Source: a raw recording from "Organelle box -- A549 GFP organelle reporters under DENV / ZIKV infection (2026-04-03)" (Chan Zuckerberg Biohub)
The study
Live A549 human lung adenocarcinoma cells, each well carrying one GFP-tagged organelle marker, are imaged in 3D every 6 h on a spinning-disk confocal in two uninfected wells, one dengue-infected and one Zika-infected well. Filming began a few hours after virus was added to the infected wells; the dose is not given.

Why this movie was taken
It is one uninfected control field (well B4) among 34 fields with this marker (17 uninfected, 8 dengue, 9 Zika), collected for comparison across conditions. Left panel: GFP-tagged RPL36, a ribosome marker, as a maximum projection that may not span the whole cell depth, at gamma 0.7 with fixed contrast; the brightest parts can saturate. Right panel: label-free phase of the same field, one plane. Scale 0.352 µm per pixel; no scale bar or clock is printed. Only 4 frames, at 0, 6, 12 and 18 h after the first, so cells can move, divide or detach unseen between them. Bleaching, drift and focus are not corrected. Fields of one well may overlap and are not independent replicates.

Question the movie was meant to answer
In uninfected cells, how do the distribution and brightness of the RPL36 signal, and the cells' number, shape and arrangement, compare across 18 h, and does anything change?

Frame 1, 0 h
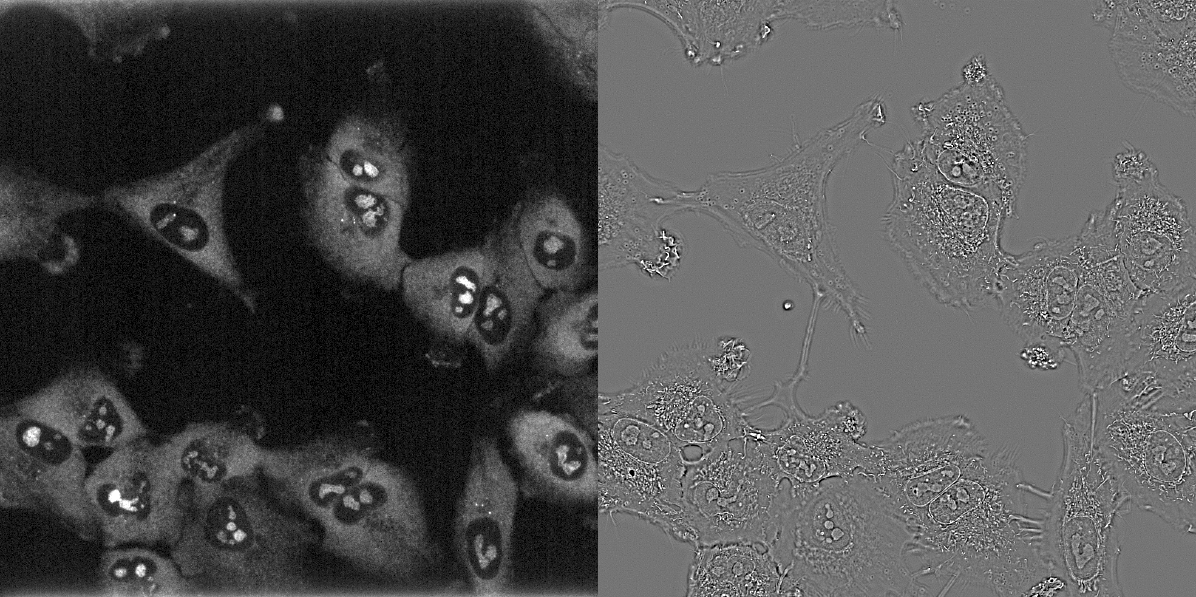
These uninfected A549 cells, an epithelial line from a human lung adenocarcinoma, are presumably growing and so making ribosomes, and GFP-RPL36 follows one protein of the large subunit. From other work, ribosomal proteins are made in the cytoplasm, imported into the nucleus and assembled with new rRNA in nucleoli; the pre-60S particles then cross the nucleoplasm and are exported to translate.

The signal fits that route: nucleoli are brightest, the cytoplasm carries a broad, even pool, and the nucleoplasm between them is dark, as expected if subunits pass through without accumulating. GFP alone cannot separate free RPL36 from assembled subunits, or show that they are translating. Nucleoli range from compact round bodies to lobed, branching ones, and their brightness differs between neighbours, probably reflecting differing expression or biogenesis, though the brightest are saturated in several cells.

About seventeen nuclei are clear, all interphase, with no mitotic figure evident. The cells form subconfluent islands with free space; closely paired nuclei may belong to recent sisters. A stretched, triangular cell with long, thin processes looks motile, and fine fibres fringe several margins.

The 18 h series asks whether this ribosome pattern and cell arrangement hold without virus, the baseline for judging dengue and Zika.

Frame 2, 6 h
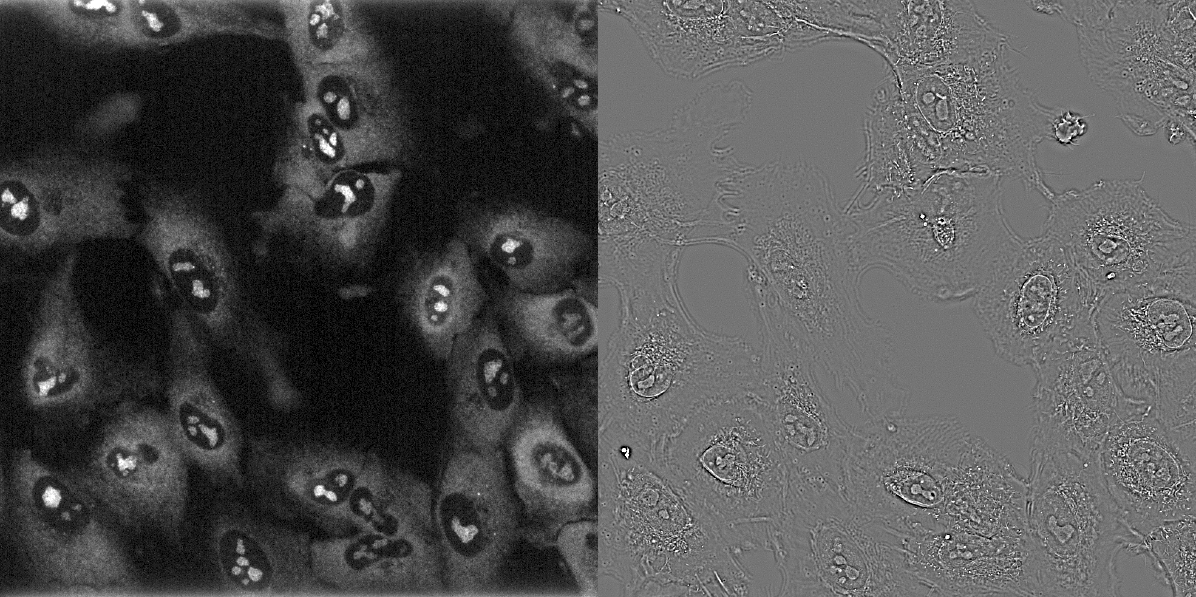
The cells are filling the open space by spreading and migrating, while their ribosome pathway keeps the same layout. Bright nucleoli, dark nucleoplasm and a diffuse cytoplasmic RPL36 pool persist in every clear nucleus, so the basic distribution is holding without virus.

About two dozen nuclei are now visible, up from roughly seventeen. Division and immigration could both contribute; no mitosis is caught, and a 6 h gap can hide an entire one. Several cells have pushed out broad, thin lamellae, ruffled in phase, into the former gap. The stretched triangular cell is probably the one still near its old place, judging by its two nucleoli; it has lost its upper process and elongated, supporting the motile reading.

RPL36 fades toward these flattened margins, probably because the cytoplasm is thinner there, though focus or bleaching may contribute. Many nucleoli stand out more strongly against the cytoplasm, but with cells exchanged and focus uncorrected, this does not establish increased ribosome biogenesis.

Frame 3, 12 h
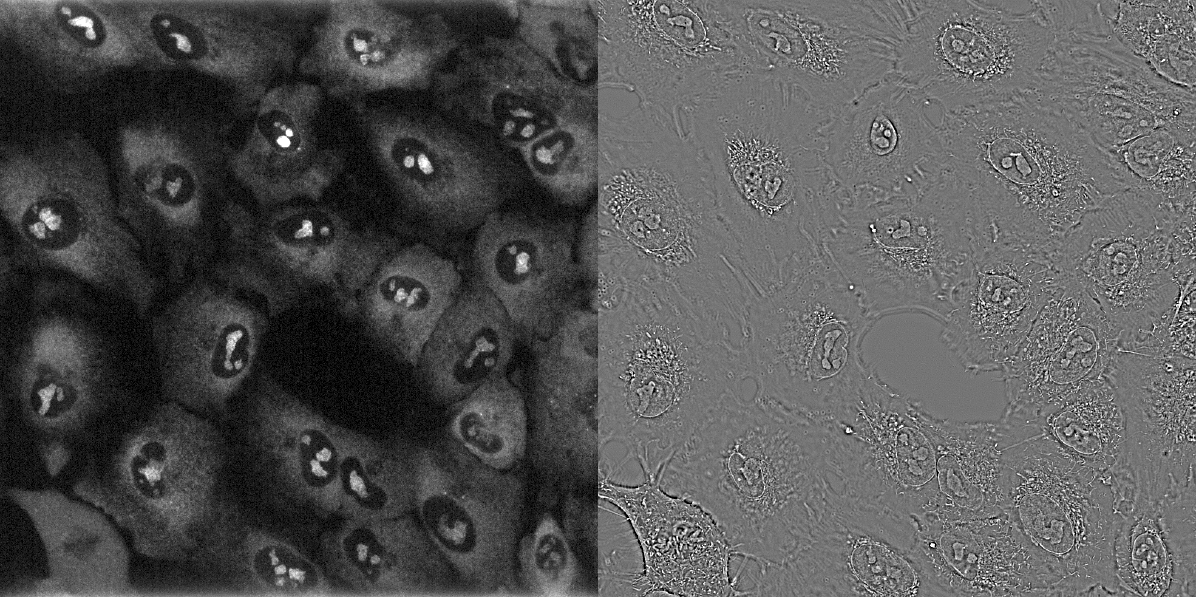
One cell is caught in mitosis while its neighbours finish closing the open space. In the lower-left corner cell RPL36 is even, with no nucleoli and no round nuclear outline, only a dark bar about 13 by 8 µm. Phase shows short, thick, worm-like bodies there, almost certainly condensed chromosomes keeping ribosomes out, so the cell is probably in prometaphase or metaphase. Its margins are drawn in, dense and fringed with fine fibres. From other work, nucleoli and the nuclear envelope break down in prophase [PMC9151767], and margins retract at mitotic entry, leaving retraction fibres [PMC9106588]. This shows RPL36 leaving its nucleolar store as a cell divides, without virus.

Elsewhere, cells have chiefly spread and dispersed: about two dozen interphase nuclei remain, much as at 6 h. The crowded trio near the top has separated; nucleolar patterns suggest its members are three well-spaced cells now, though a 6 h gap leaves identities uncertain. Thin, striated lamellae carry almost no RPL36, supporting the view that flat margins hold too little cytoplasm to register. One large smooth-edged gap remains, its curved border possibly under actin tension.

Interphase ribosome layout holds: bright nucleoli, dark nucleoplasm, diffuse cytoplasm. One cell near the top centre has compact, very bright nucleoli, perhaps individual variation or focus.

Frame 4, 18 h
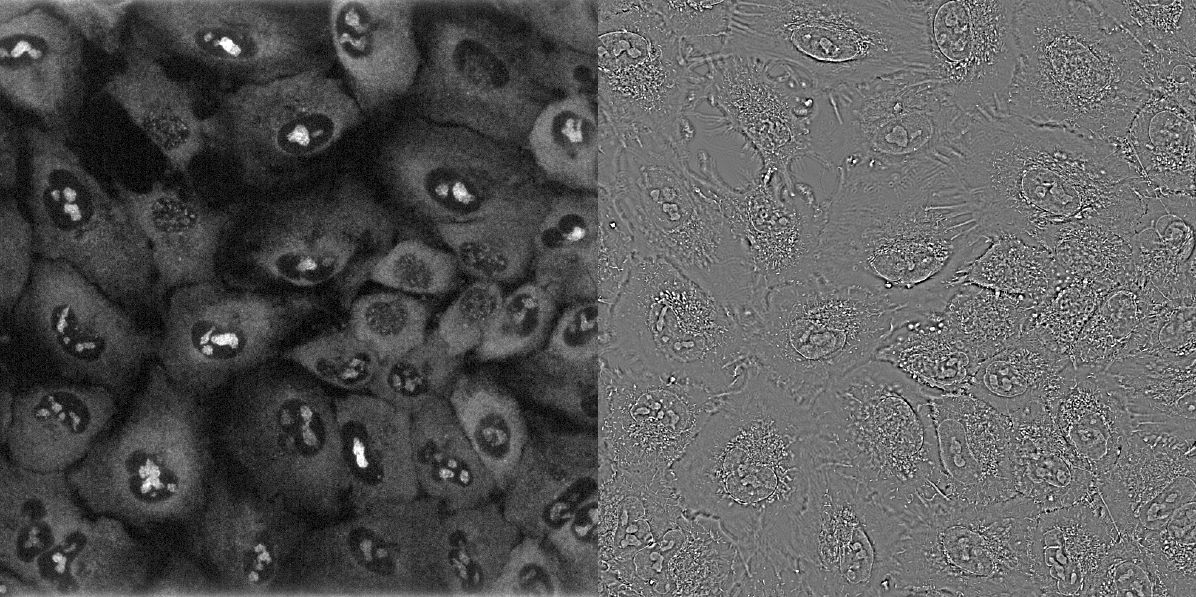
Several cells have divided since 12 h, most likely, and are rebuilding nucleoli. Clear nuclei rise from about two dozen to nearly forty, although immigration may add some. Two upper-left neighbours, still joined by a narrow strand in phase, lack large nucleoli; RPL36 instead forms many fine spots across both nuclei. Right of centre, where a few cells with large nucleoli lay at 12 h, about seven small cells now crowd together: four are speckled in the same way, and three have small or dim nucleoli, perhaps slightly later.

From other work, nucleoli disassemble in mitosis, and small prenucleolar bodies form at its end and coalesce into new nucleoli [PMC5705821]. Matching neighbours, small cell size and the strand favour this over nucleolar stress. A broad cell at upper right differs: its large nucleus holds only a faint RPL36 haze and no clear nucleoli in phase, so it may instead be entering mitosis, or be out of focus.

The 12 h gap is now occupied. RPL36-free patches crossed by fine fibres flank the upper-left pair, probably where its parent rounded up and left retraction fibres. Two adjacent nuclei with nucleoli lie where the mitotic corner cell was, compatible with its daughters but unproven.

Elsewhere, bright nucleoli, dark nucleoplasm and diffuse cytoplasm persist. Uninfected cells thus keep the interphase layout over 18 h while crowding; speckled nuclei can occur without virus.

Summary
Uninfected A549 cells make ribosomes as they grow. From other work, RPL36 is imported into the nucleus, joins large subunits in the nucleolus, and leaves as those subunits are exported. Throughout 0–18 h most cells fit this layout, with bright nucleoli, dark nucleoplasm and a diffuse cytoplasmic pool.

What changed was mainly the cell population. At 0 h, about 17 clear nuclei lay in islands separated by open space. By 6 h there were about two dozen, several of them at the field's borders, and cells had spread thin lamellae into the gaps. By 12 h spreading had closed most of the space with little net gain in nuclei, leaving one large smooth-edged gap. One corner cell was almost certainly in mitosis: drawn-in margins with retraction fibres, no nucleoli, and a dark bar in RPL36 where phase shows condensed chromosomes. By 18 h the gap was occupied and clear nuclei reached nearly forty. Several small or paired cells carried fine RPL36 spots instead of large nucleoli, probably early-G1 daughters rebuilding them. One mitosis is therefore seen and further divisions are inferred; immigration may also contribute.

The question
The movie answers this partly. RPL36 distribution in interphase cells is stable in all four frames; the exceptions look tied to the cell cycle, namely the mitotic cell at 12 h and the speckled nuclei at 18 h. Cell number and arrangement clearly change: nuclei in the field slightly more than double between 0 and 18 h, and separate islands become a nearly continuous sheet. Shape shifts from compact or stretched cells (0 h) to broad, flattened ones (6–12 h), with small, crowded cells added at 18 h.

Brightness is only partly resolved. With the display gamma undone, RPL36 around nuclei falls by about a quarter from 0 to 6 h and then stays nearly level, which fits flattening better than steady bleaching, though focus is not excluded. The median nucleolar peak is lower at 18 h, partly because speckled nuclei have only about half the peak signal of the others; bright nucleoli saturate, so this is not a measure of biogenesis. One field cannot represent the uninfected wells or show a viral effect, although other uninfected fields also contain mitotic cells.

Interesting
1. Speckled nuclei cluster at 18 h, in an upper-left pair still joined by a strand and in small cells right of centre. They are probably daughters of recent divisions, perhaps partly synchronised; nucleolar stress is an alternative. I am fairly confident of early G1, since mitosis with loss of nucleoli is seen at 12 h. Imaging every 5–10 min with a chromatin marker and fibrillarin or NPM1 would test it.

2. Nucleolar shape and RPL36 brightness vary widely between neighbours in every frame, from compact spots to branched bodies. This could reflect cell-cycle stage, rRNA synthesis rate or transgene expression. The variation is clear, though its cause is mostly unknown. EU labelling of new rRNA, a cell-cycle reporter and total RPL36 staining in the same cells would separate these.

3. Broad lamellae at 6–12 h carry little RPL36, while phase granules gather around nuclei. Thinness probably explains most of it, but ribosomes could also be excluded by dense actin. My confidence in true exclusion is low. The ratio of RPL36 to an inert cytoplasmic fluorophore in full 3D stacks would decide.

